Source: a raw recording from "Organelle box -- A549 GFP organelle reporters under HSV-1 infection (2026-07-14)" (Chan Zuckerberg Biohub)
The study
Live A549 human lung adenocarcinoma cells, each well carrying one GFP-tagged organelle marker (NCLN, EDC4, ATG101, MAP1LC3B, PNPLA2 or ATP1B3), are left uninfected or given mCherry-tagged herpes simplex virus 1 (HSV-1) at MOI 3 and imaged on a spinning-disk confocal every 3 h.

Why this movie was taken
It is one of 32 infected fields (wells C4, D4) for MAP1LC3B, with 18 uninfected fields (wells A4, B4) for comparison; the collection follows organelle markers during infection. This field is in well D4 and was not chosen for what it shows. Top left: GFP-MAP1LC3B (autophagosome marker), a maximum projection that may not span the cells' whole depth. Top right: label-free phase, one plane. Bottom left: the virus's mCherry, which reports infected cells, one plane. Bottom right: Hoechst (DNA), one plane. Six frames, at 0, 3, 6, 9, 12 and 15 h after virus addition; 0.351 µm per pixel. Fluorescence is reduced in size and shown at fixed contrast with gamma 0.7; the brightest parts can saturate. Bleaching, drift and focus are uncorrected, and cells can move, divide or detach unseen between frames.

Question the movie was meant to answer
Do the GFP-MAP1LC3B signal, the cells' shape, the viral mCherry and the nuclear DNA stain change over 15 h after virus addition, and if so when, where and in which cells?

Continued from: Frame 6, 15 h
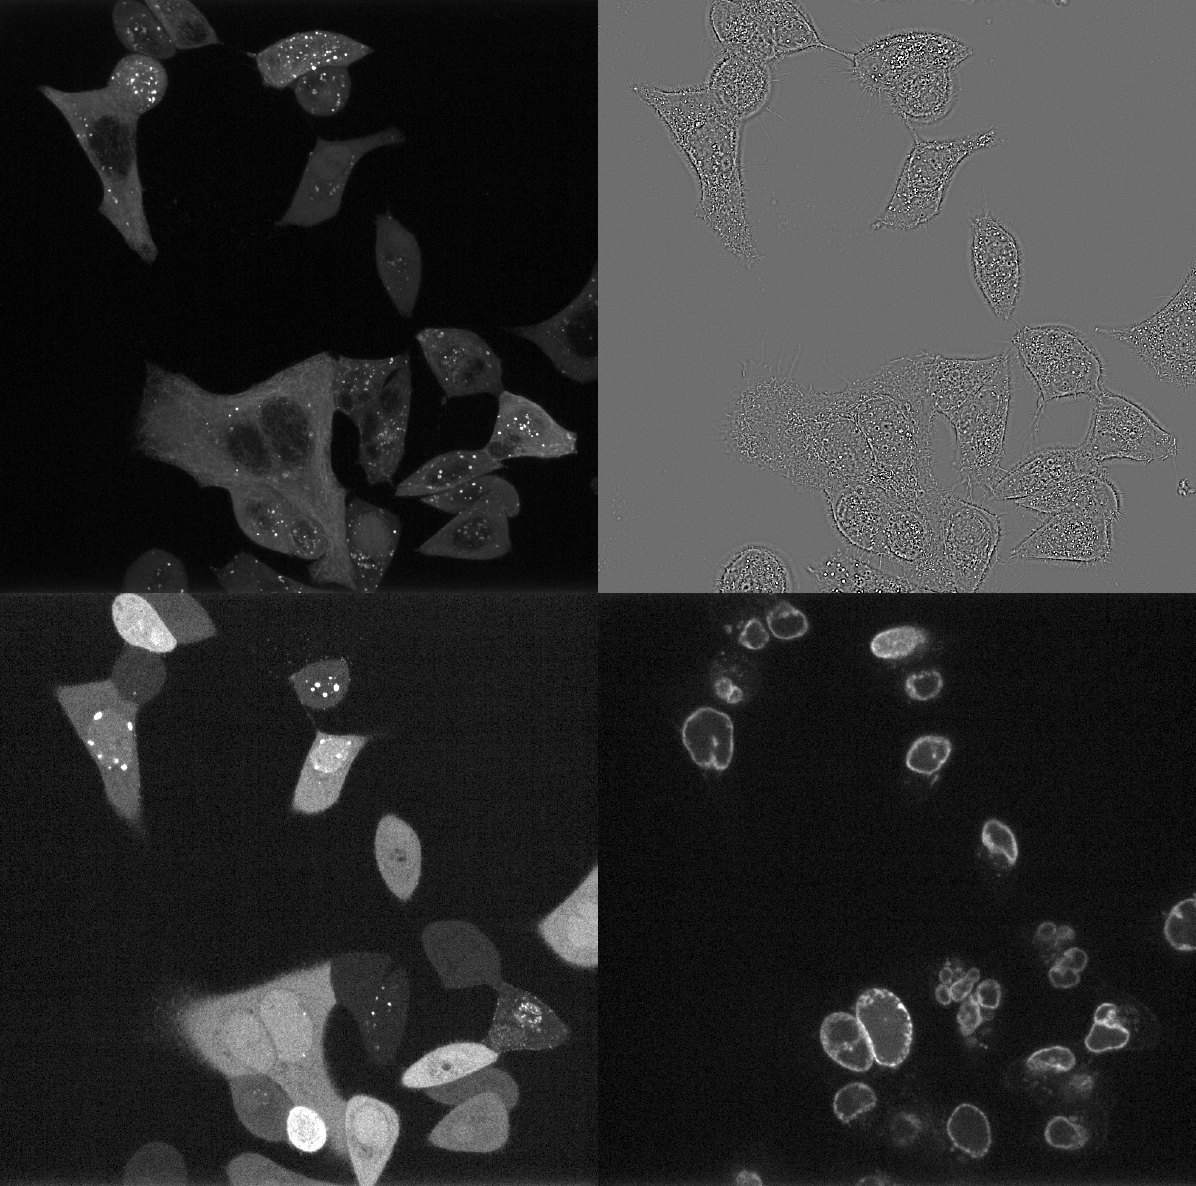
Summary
HSV-1 expresses and replicates its genome in the nucleus, while LC3B moves between a diffuse pool and puncta that may mark autophagosomes. At 0 h the A549 cells were spread, with mostly diffuse LC3B, some filaments and scattered puncta, and no detectable mCherry. By 3 h many had contracted and separated, leaving probable retraction fibres, when only one rounded cell gave a trace of mCherry; by 6 h the area they covered had fallen by about 40%. At 6 h mCherry was clear in a subset, and some nuclei developed chromatin rims around Hoechst-poor interiors, as expected if viral compartments displace host DNA. From 9 to 15 h mCherry brightened and reached later cells, bright foci formed in some nuclei, and chromatin rims became common. Two lower-cluster cells probably fused between 3 and 9 h. Bright LC3B puncta became more numerous at 6–9 h, most obviously in several weakly expressing or mCherry-negative cells, then faded in many cells by 15 h while brightening in a strongly expressing one or two. Diffuse LC3B dimmed. Contraction was partly reversible: several cells respread, and none visibly lysed.

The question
The movie, read with the uninfected fields, answers much of it. Shape changes first, in many cells by 3 h, with covered area lowest at 6 h; three uninfected fields instead spread over those hours, and two other infected fields also contracted, one of them more slowly, so the contraction goes with infection. mCherry is first traceable in one cell at 3 h, clear in a subset at 6 h, and rises through 15 h in most cells, asynchronously. Hoechst shows emptied, rimmed nuclei from 6 h, clearest at 9–15 h; none of the measured nuclei in the uninfected fields emptied this way, and one upper cell without diffuse mCherry keeps a filled, textured nucleus. LC3B puncta become larger and brighter in some cells at 6–12 h, also in the other infected fields but not in the uninfected ones, yet show no consistent relation to mCherry within cells. LC3B filaments persist in the lower cluster throughout. Puncta cannot separate formation from blocked clearance, and 3 h sampling loses individual histories.

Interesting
1. Viral mCherry takes two forms: bright nuclear foci in the elongated and upper-centre cells, and strong, mostly diffuse signal in several lower-right cells. These could be infection stages or different outcomes, such as efficient versus poor capsid assembly. The difference is clear; its meaning is uncertain. Identifying the tagged protein, co-staining ICP8 and capsids, and imaging more often would test this.

2. Clusters of small nuclear bodies persist from 9 to 15 h in attached, weakly mCherry-positive cells beside the lower cluster, and similar bodies appear in a right-hand cell. Some uninfected cells also have multilobed or clustered nuclei, so earlier failed mitosis or extreme lobulation seems likelier than virus-induced apoptosis, and might slow viral expression. Confidence is moderate for the association, low for cause. Lamin staining, caspase reporters and histone imaging would help.

3. Two lower-cluster cells with different LC3B levels at 3 h share one mCherry level from 6 h and have adjacent nuclei in borderless cytoplasm from 9 h, yet those nuclei emptied hours apart. Virus-induced fusion is likely, with moderate confidence, since tight apposition could look alike. Membrane labelling, mixing differently labelled cells, or a fusion-defective glycoprotein B mutant would test it.

4. One bottom cell's diffuse LC3B becomes brighter in the nucleus than in the cytoplasm at 15 h, and a large cell in another infected field shows a similar change. Altered nuclear transport or loss of cytoplasmic LC3B could explain it. Confidence is moderate for the change, low for cause. A free GFP control and lipidation-defective LC3B would separate these.

